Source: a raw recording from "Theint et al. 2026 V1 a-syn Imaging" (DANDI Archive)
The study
Lewy body dementias involve alpha-synuclein aggregates in cortical neurons and impaired visual perception. The authors inject primary visual cortex (V1) of Thy1-jRGECO1a mice with alpha-synuclein pre-formed fibrils, which seed aggregates, or a control solution, and image the awake mice through a cranial window over the following months.

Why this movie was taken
It is one of many recordings of spontaneous and visually evoked activity, and was not chosen for what it shows. Awake, head-fixed mouse 698 faces a black screen, 2 months after injection; the file does not say which injection. Two-photon imaging of upper-layer V1. jRGECO1a, a red calcium indicator, brightens in neurons and their processes when they fire; it does not report aggregates. Left: fluorescence, fixed contrast. Right: the same field as dF/F above each pixel's 30th percentile, black 0% to white +90%, smoothed; faint flickering grain is photon noise. Pixels 1.1 µm; each panel about 410 µm wide. 150 frames, 0.4 s apart (four 10 Hz frames averaged), 0 to 59.6 s, excerpted from 3000 raw frames. Frames were rigidly aligned; motion in depth remains and bleaching is uncorrected. The picture may be rotated or mirrored. No stimulus events.

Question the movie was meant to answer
Which neurons in this field are spontaneously active without patterned visual stimulation, how often, and are they active together or separately?

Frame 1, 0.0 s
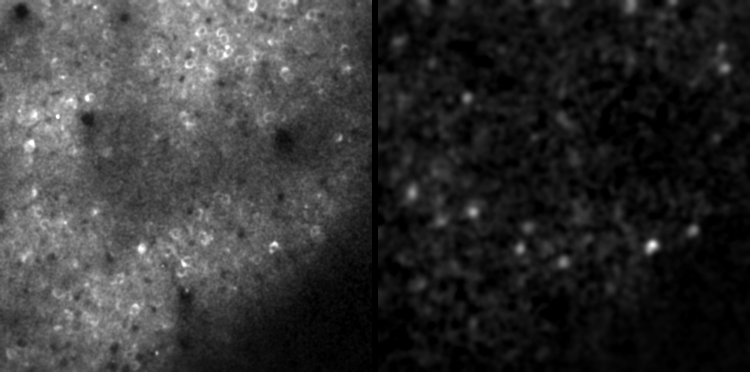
This is a patch of upper-layer visual cortex in an awake mouse. In Thy1-jRGECO1a lines the indicator is carried mainly by glutamatergic pyramidal neurons and is not apparent in glia (PMC6181368), so interneurons and glia shape this activity largely unseen. A nuclear export signal keeps jRGECO1a in the cytoplasm (PMC4846379), so many somata appear as rings in a glowing neuropil of dendrites and axons. The round dark gaps are probably blood vessels crossing the plane, and the dim corner is probably shaded or poorly illuminated, so silence there means little.

When a neuron spikes, voltage-gated channels admit calcium and the indicator brightens. In V1 of anaesthetised Thy1-jRGECO1a mice the signal then halves in about 110 to 180 ms (PMC6181368). Each 0.4 s frame therefore mostly reports spikes within or just before it, and a cell lit over several frames has probably kept firing. Without patterned input, firing is driven by recurrent, thalamic and arousal-related signals, and the recording asks whether cells fire alone or together.

Right now the network is sparsely active: roughly a dozen soma-sized spots rise above baseline, scattered among many quiet neighbours, and several match identifiable cell bodies. The strongest belongs to a bright ring-shaped neuron near the shaded corner. The neuropil is only slightly raised, by about 5%, which argues against a population-wide event, but one frame cannot show whether these cells started together. The injection is unknown, and aggregates are invisible here.

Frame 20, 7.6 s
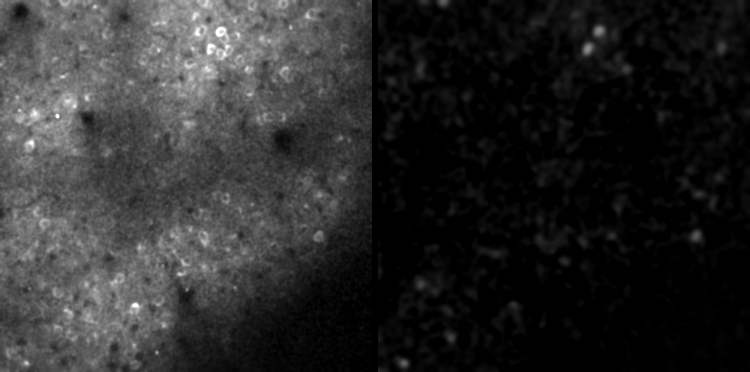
The network stays sparsely active, but its active members keep changing: most cells lit at the start have gone quiet, and others have fired in turn. The strong ring-shaped neuron near the shaded corner fades by 1.2 s, is silent by 2.4 s, and is weakly lit once more at 2.8 s. A neuron beside the lower vessel comes and goes: it is strongest at 0.4 s, dark from 1.6 to 2.0 s, lit at 2.4 s, and lit again from 5.6 to 6.4 s. With such gaps between its signals, it probably fires several separate bursts rather than one long one. Near the right-hand vessel, one neuron flares strongly at 4.0 s and is dark by 5.2 s, probably a short burst, with few companions.

Some activity is shared locally. At 6.4 s a loose group of four neurons around the lower vessel brightens weakly, including the one that has fired repeatedly. Now two neurons about 25 µm apart in the upper cluster are lit together, one of them apparently also active at 1.2 s. Common input or recurrent connections could explain this, as could chance; slight motion in depth might mimic some of the weak rises. No field-wide event is seen.

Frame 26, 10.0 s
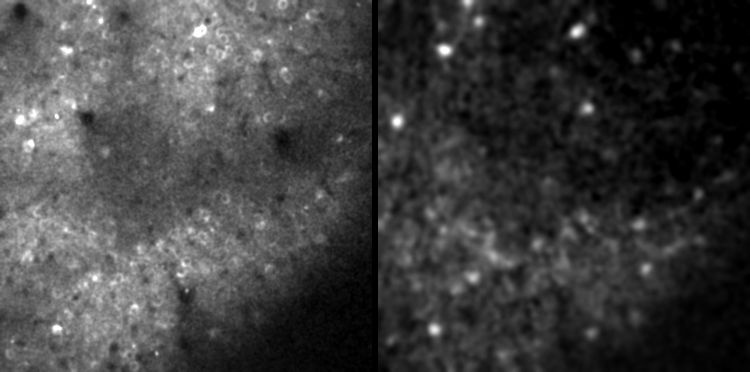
Until 9.2 s the neurons keep taking turns. The upper pair fades over about a second, the repeatedly firing cell beside the lower vessel brightens weakly again at 8.0 to 8.4 s, and a previously inconspicuous neuron above the left-hand vessel flares at 8.8 s, is weaker at 9.2 s and barely above its surroundings at 9.6 s. That is probably a brief burst followed by calcium clearance, with no equally bright companions.

At 10.0 s about fifteen separated somata are lit, at least five of them strongly, and the neuropil brightens by about 16% across the lower half but less above. This could be a shared activation, for example by arousal, but the tissue itself has moved in depth: fine detail blurs at 9.6 s, and by 10.0 s many cell outlines across the field have been replaced by a different set, including in the upper cluster. Some cells have therefore probably entered focus rather than fired. In other V1 recordings, running both shifts the focal plane by microns and raises activity (PMC7318612), so movement and arousal could occur together here, and I would not yet call this synchrony.

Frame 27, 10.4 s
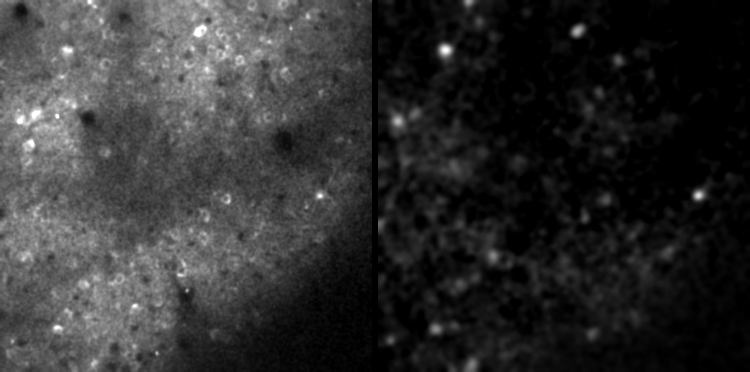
The apparent shared activation at 10.0 s has largely collapsed within one frame. The neuropil brightening across the lower half falls from about 16% to 6%, and the curved streaks above the lower vessel break up, leaving one faint spot. The speed alone does not separate the explanations: in Thy1-jRGECO1a mice the signal can halve in under 0.2 s (PMC6181368), so a brief shared input could end this fast. The unevenness of the rise, strong in the lower half and almost absent at upper right, fits tissue tilting or shifting in depth, and the cell outlines still belong mostly to the newly entered depth, with some changing again. Movement therefore remains likely, and a brief arousal-linked input possible.

The bright somata do not behave as a unit. The one at upper left stays strong, while those at the left edge, in the upper cluster and at lower left dim, and the one below the upper cluster is lost. Meanwhile, a small soma beside the shaded corner goes from faint to among the brightest, probably a fresh burst, though entry into focus could contribute.

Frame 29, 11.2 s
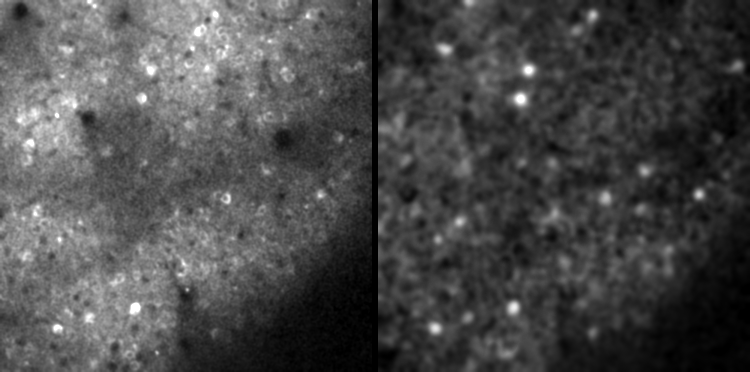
The network becomes more widely active, and some of the firing overlaps. Between the upper cluster and the left-hand vessel, one neuron lights at 10.8 s and strengthens by 11.2 s, when a neighbour about 30 µm away appears beside it at full strength. Their onsets are staggered, but the second soma could not be seen at all at 10.8 s and the tissue shifts further in depth between these frames, so it may have entered focus already active. A neuron left of the lower vessel also brightens sharply at 11.2 s, while two below the right-hand vessel remain active from 10.8 s. The upper-left soma fades stepwise, through slower firing or a change of focus.

At 11.2 s the neuropil brightens by nearly a fifth across almost the whole illuminated field, more evenly than at 10.0 s. Many dendrites and axons may be receiving or carrying shared input, perhaps linked to arousal, and the even spread makes a real network contribution plausible. Cell outlines are still changing in the upper cluster and at the left edge, however, so movement in depth could contribute. Many somata remain quiet, so this is not uniform recruitment.

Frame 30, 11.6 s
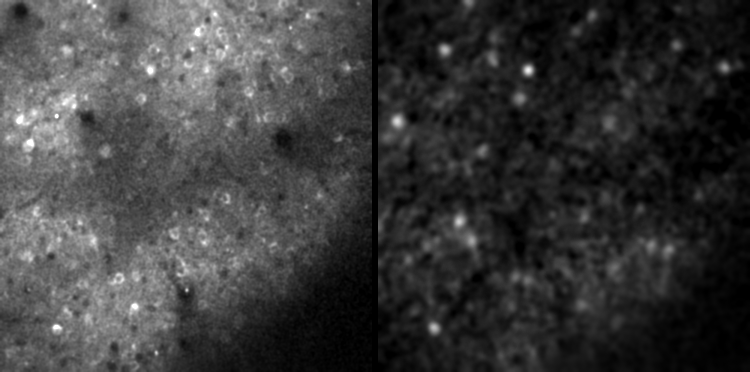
The wider activation seen at 11.2 s is waning: within 0.4 s the neuropil falls by about half across almost the whole illuminated field, though it stays raised, and about fourteen somata remain lit. A fall of this size can be calcium clearance, because the signal in Thy1-jRGECO1a neurons halves in under 0.2 s in other recordings (PMC6181368). Movement is an equal candidate: ring-shaped somata sharpen above the lower vessel as other cell outlines fade, so the tissue is still shifting in depth.

The pair between the upper cluster and left-hand vessel separates: the upper neuron stays strong while the lower dims sharply, probably because its burst ended earlier. The neuron left of the lower vessel and the two below the right-hand vessel lose most of their signal, perhaps partly by leaving focus. A left-edge neuron brightens instead, by firing or by entering focus, while the upper-left and lower-left somata persist. Firing still looks staggered, without common recruitment.

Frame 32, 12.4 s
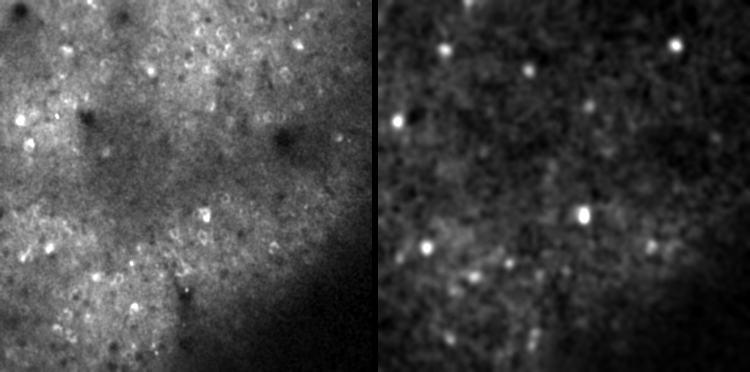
Neurons keep becoming active at different times, and two rises look more convincing as firing. One soma well above the lower vessel climbs from weak at 11.6 s to moderate at 12.0 s and is among the brightest in the field at 12.4 s. Another at upper right also brightens in two steps. Rises sustained at fixed positions fit calcium accumulating over repeated spikes. The ring-shaped neuron by the shaded corner, strongest at the start of the recording, is strongly lit again at 12.0 and 12.4 s. Their overlap could be shared input or chance. A lower-left neuron flares at 12.0 s and stays strong, while its neighbour, equally bright beside it at 12.0 s, has dimmed sharply, so even close cells do not fire as a unit.

The upper-left and left-edge somata nearly vanish together at 12.0 s, then return together. Their cell bodies also fade and reappear in the fluorescence, which points to the tissue moving out of focus and back. The neuropil rises again, by about 11 to 13% across most of the illuminated field with a stronger patch at lower left. Shared input may contribute, but outlines are still those of the shifted depth, so this is not a clean network signal.

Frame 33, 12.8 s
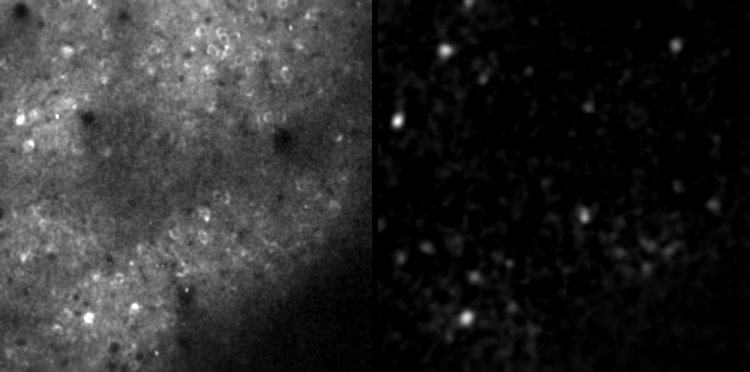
Most of the neurons lit at 12.4 s dim together, leaving the network sparse again, while a few follow their own course. The soma well above the lower vessel drops from among the brightest in the field to moderate, and its ring stays visible in the fluorescence, so it probably stopped firing and is clearing calcium. The upper-right soma and the strong lower-left one also fade. The upper-left and left-edge somata stay bright, and a soma further down at lower left, moderately lit at 10.8 to 11.2 s and weak since, flares, probably in a fresh burst, though entry into focus is possible.

The neuropil darkens to baseline across nearly the whole illuminated field. A brief shared input ending could explain the joint fall, but some cell outlines change again, as if the tissue were beginning to return toward its earlier depth. The overlap at 12.4 s is therefore weak evidence for coordinated firing.

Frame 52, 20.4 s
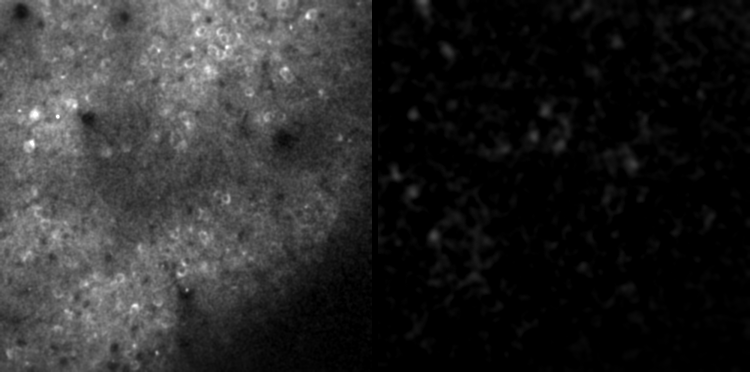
The network first falls almost silent and then resumes sparse, staggered firing as the tissue settles back near its earlier depth. By 14.0 s the somata lit at 12.8 s have lost their signal and the neuropil is dark almost everywhere. The left-edge soma is lost by 13.6 s while outlines around it largely hold, so it probably stopped firing, though a small change of focus is not excluded.

The neuropil then flickers by a few percent from frame to frame. Flicker of this size also occurs in recordings of this and other mice with steadier focus, so it is weak evidence for shared input here.

Individual neurons differ more clearly. The small soma beside the shaded corner is lit from 14.8 to 16.4 s, about 2 s, probably by sustained spiking. One at upper right flares strongly at 16.4 s, while another right of the upper cluster flares at 16.8 s and is gone by 18.0 s. A soma midway between the left- and right-hand vessels is lit from 15.2 to 16.0 s and again from 18.0 to 19.2 s, probably firing repeatedly. At 18.8 to 19.2 s the upper-right neuron fires again together with one about 90 µm below it, and alone outlasts it at 19.6 s. Having fired without this partner at 16.4 s, it is at most an occasional companion. By 20.4 s only weak spots remain.

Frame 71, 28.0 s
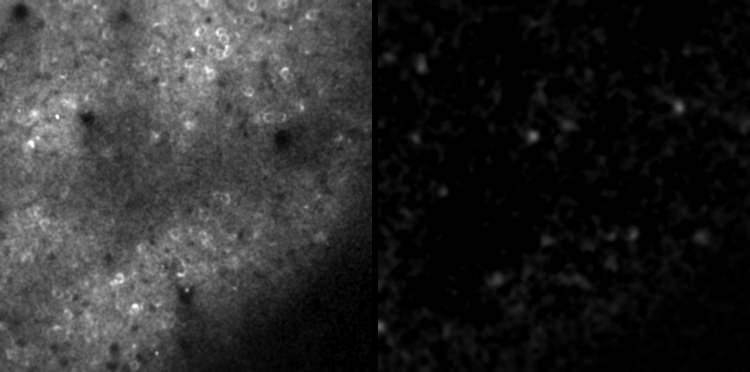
A few neurons now fire much more strongly than their neighbours, again in sequence. The lower-left one flares first, at 23.6 s, when a far-right soma beside the shaded corner is only moderate. At 24.0 s both are bright, with a third up and left of the lower vessel; they lie about 95 to 290 µm apart. They brighten sharply in the fluorescence while surrounding outlines hold, so these are probably strong bursts rather than cells entering focus. By 25.6 s the first two have faded. The far-right soma dims at 24.4 s but is strong again from 25.2 to 25.6 s, probably by firing anew, when a soma right of the lower vessel flares. Overlap without a shared time course suggests chance or loose common input.

The weaker groups, about five somata in a raised neuropil patch at lower left at 21.6 s and three above the right-hand vessel at 22.8 s, may share local input, though depth motion is possible. At 24.8 and 26.8 s neuropil rises slightly across the field with few strong somata, no more than its ordinary flicker. By 28.0 s the network is sparse again.

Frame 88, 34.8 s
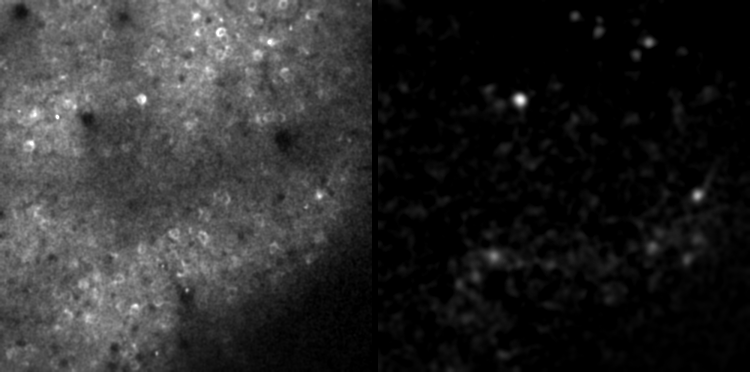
The network passes through a brief near-silence at 28.4 s and then resumes sparse, staggered firing. At 30.4 s neuropil rises slightly along with about six scattered somata, and by 31.2 s almost all of this has gone; the neuropil change is within its usual flicker, so it says little about shared input.

Single neurons show more convincing activity. A soma up and left of the lower vessel is lit at 30.4 to 30.8, 32.4 and 33.6 s but not at 31.2 s, probably firing repeatedly, and a cell beside the left-hand vessel is lit at 30.4 s. A neuron near the shaded corner is lit from 32.8 to 33.6 s, nearly dark at 34.0 s and strong again at 34.8 s, when a thin process leading from it also lights up. This is probably a dendrite carrying calcium from back-propagating spikes, which supports real firing. A left-edge soma shares its 33.6 s activity but is gone by 34.8 s, when a neuron right of the left-hand vessel flares from near baseline to brightest in the field while outlines around it hold. Partners change from burst to burst, so these cells do not act as a fixed ensemble over these seconds.

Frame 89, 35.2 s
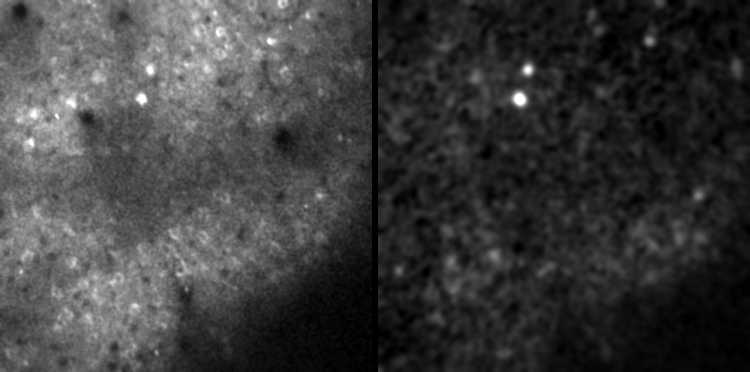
Two neighbouring neurons right of the left-hand vessel are now active together, with staggered onsets. The one that flared at 34.8 s strengthens further at the same position, probably because continued spiking adds calcium faster than it is cleared. A second soma about 35 µm above it goes from undetectable to nearly as bright. Both lie within about 1 µm of the pair seen at 11.2 s and look alike in the fluorescence, so this is very probably the same pair, and again the lower neuron leads by a frame. A repeated order could reflect a connection or shared drive.

Movement offers another explanation. The sharp rings above the lower vessel blur into streaks and neuropil rises by about 10% across nearly the whole illuminated field, as the tissue again begins to leave its usual depth. The upper soma may simply be entering focus each time, whereas the lower one had flared before the shift began and is more secure as firing. The neuron near the shaded corner dims and its process is lost, and most active upper-cluster somata fade, partly perhaps by leaving focus. Arousal-linked input could add to the broad rise.

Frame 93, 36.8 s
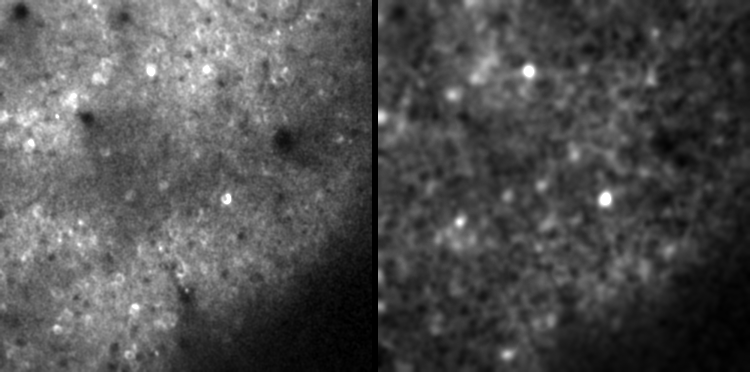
The tissue settles at a different depth, and much of what now lights up resembles the busy episode at 10 to 12.8 s. By 35.6 s the left-edge and upper-left somata of that episode are strong at the same positions, and the lit count rises from about six to seventeen. Matching cell outlines return with them, so refocusing onto these cells explains part of the increase. The same movement could also accompany arousal, although in darkness only about a quarter of V1 excitatory neurons respond to running (PMC5030095).

Cells still differ while this depth holds. The lower member of the neighbouring pair drops by 35.6 s but keeps a dim ring, so its burst has probably ended. The upper one dims at 36.0 s, then recovers at 36.4 and 36.8 s, by renewed spiking or better focus. About 165 µm away, a neuron down and left of the right-hand vessel has a visible ring at 35.6 and 36.0 s before it brightens strongly at 36.4 s, so this is probably real firing. Another beside the lower vessel flares at 36.4 s.

At 36.8 s neuropil rises by about a fifth across nearly the whole field, the largest rise yet, while the left-edge and upper-left somata fade.

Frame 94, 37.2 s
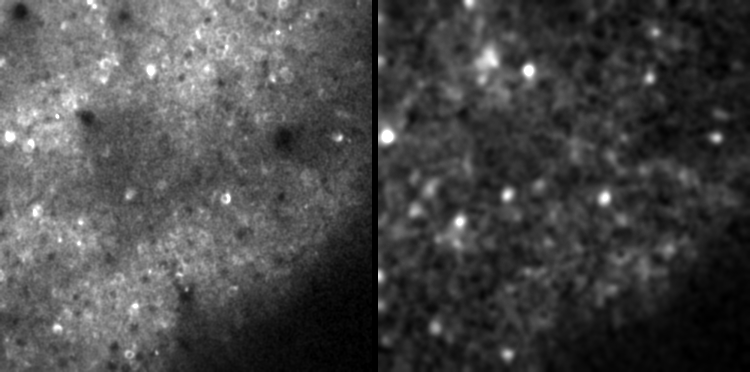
The network recruits still more neurons while the neuropil rise begins to ease. About twenty somata are lit, the most so far. The left-edge neuron goes from barely above the raised neuropil to among the brightest in the field. The ring beside it stays in focus, so this is probably a fresh burst. A soma about 95 µm below and right of the left-hand vessel, weaker at 36.8 s, brightens strongly in place, and another further down and left of it, already strong at 36.8 s, stays bright. The upper member of the earlier pair also stays strong, while the neuron down and left of the right-hand vessel remains near its peak with its ring intact.

These cells overlap but reach their peaks in different frames, so loose shared input or chance fits better than one synchronous event.

The neuropil slips from about 20% to 16% above baseline, still a strong rise, as outlines sharpen in the upper cluster and a ring above the lower vessel fades. The tissue remains at the displaced depth, so a brighter layer in focus probably contributes to the rise and to the number of visible cells, and may explain the new upper-left patch and weaker lower-left spots.

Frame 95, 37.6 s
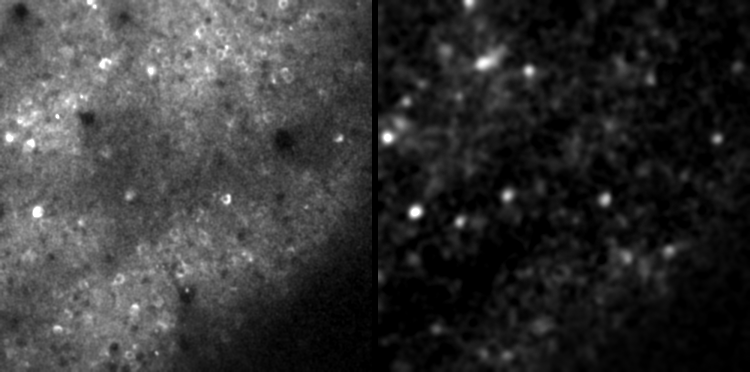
One neuron completes its rise while most cells that were active at 37.2 s decline, so the turn-taking continues. It lies about 115 µm below and left of the left-hand vessel, was moderate at 37.2 s and is now among the brightest in the field. Its ring was already in focus, so fresh spiking is the best explanation. The left-edge neuron stays strong, but the soma below and right of the left-hand vessel, the upper member of the earlier pair and the neuron down and left of the right-hand vessel all dim at fixed positions. They have probably slowed firing and are clearing calcium. Because the new burst peaks as the others fall, it does not look like part of a shared volley.

The neuropil falls from about 16% to 5% above baseline across nearly the whole illuminated field. The overall depth is still the displaced one, so this fall need not be a return of the usual plane and may include waning shared input. Small bright profiles at lower left vanish and left-edge outlines change, however, so smaller motion probably contributes and may exaggerate the joint dimming. The upper-left patch narrows onto a ring-shaped cell body that was faint at 36.8 s, which may be firing or entering focus.

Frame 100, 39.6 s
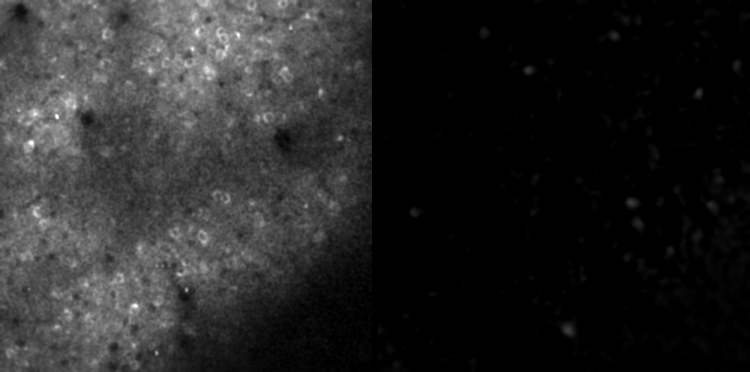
The network runs through a few more staggered bursts and then falls almost silent. The upper member of the earlier pair, only slightly dimmer at 37.6 s, is at full strength from 38.0 to 38.8 s. A different neighbour about 20 µm away joins it at 38.0 s, peaks at 38.4 s and is nearly gone by 38.8 s. Local connections or common input could explain the overlap, but their courses differ. The neuron below and left of the left-hand vessel stays strong until 38.4 s, then drops sharply, leaving a dim ring, as if spiking stopped and calcium cleared. Later, a soma below the right-hand vessel lights at 38.8 to 39.2 s, and one above it flares at 39.2 s.

By 39.6 s neuropil and somata lie near or below baseline almost everywhere. Rings sharpen in the upper cluster and above the lower vessel because the tissue has moved back near its usual depth over the last second. The upper pair member disappears during that return, so its loss cannot be read simply as the end of firing. Shared input may also have subsided, but the busy spell begins and ends with the depth shift, so this is not proof of a network-wide silence.

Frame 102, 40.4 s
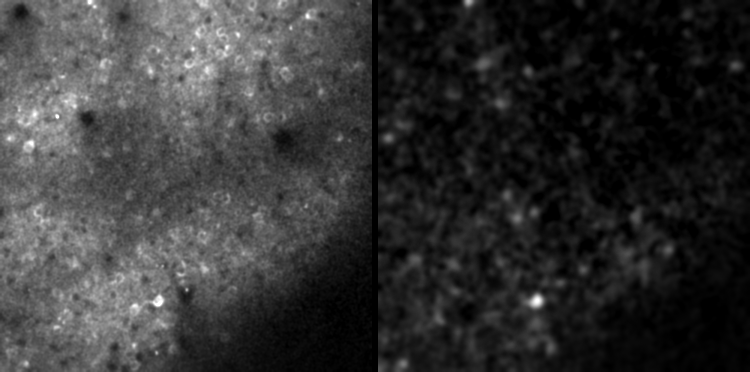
The near-silence lasts through 40.0 s. It ends abruptly at 40.4 s with a single strong neuron rather than a volley. That cell lies about 30 µm left of the lower vessel and goes from undetectable in dF/F to by far the brightest in the lower field. A faint ring with the same outline was already in focus at 39.2 to 40.0 s, so the cell was present and quiet beforehand, and a burst of spikes is the best explanation.

Neuropil rises by about 5% at the same time across much of the illuminated field, with mostly weak somatic spots elsewhere. Arousal-linked input could do this, but rings fade above the lower vessel and outlines change in the upper cluster and at the left edge: the tissue has shifted part of the way back toward the displaced depth. This strengthens the view that the preceding darkness was partly a change of focus, not a true network silence.

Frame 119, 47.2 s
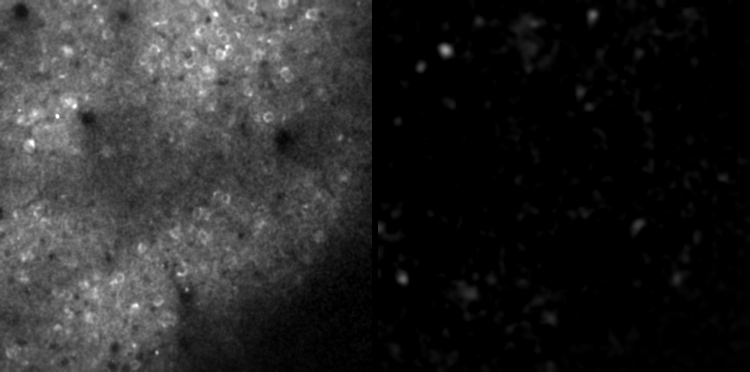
The network becomes busier, with about nine lit somata per frame against four or five earlier, still through staggered firing, and then falls nearly silent. From about 40.8 to 46.4 s the tissue rests steadily at an intermediate depth, so changes in single cells are easier to trust here. The strong neuron left of the lower vessel fades stepwise over 40.8 and 41.2 s. About 75 µm left of that vessel, another neuron is among the brightest of the recording so far at 43.6 to 44.0 s, weaker at 44.4 s and undetectable by 44.8 s. Its ring is in focus before and after, so this was a real, brief burst. A cell about 25 µm to its left is lit at 41.6 to 42.4 s, dark during the flare, and lit again at 44.4 s, so these neighbours alternate rather than fire together.

Other neurons stay engaged longer. A left-edge soma strengthens from 44.0 s and is near the display maximum at 45.2 to 45.6 s, an upper-left soma is lit from 40.8 to 47.2 s, and one at the upper cluster's left margin comes and goes, all probably through repeated spiking. Up to fifteen somata overlap at 44.8 s, many in the upper left, perhaps through loose shared input.

By 47.2 s neuropil is at or below baseline almost everywhere as the tissue leaves this depth, so the quiet is partly a change of focus.

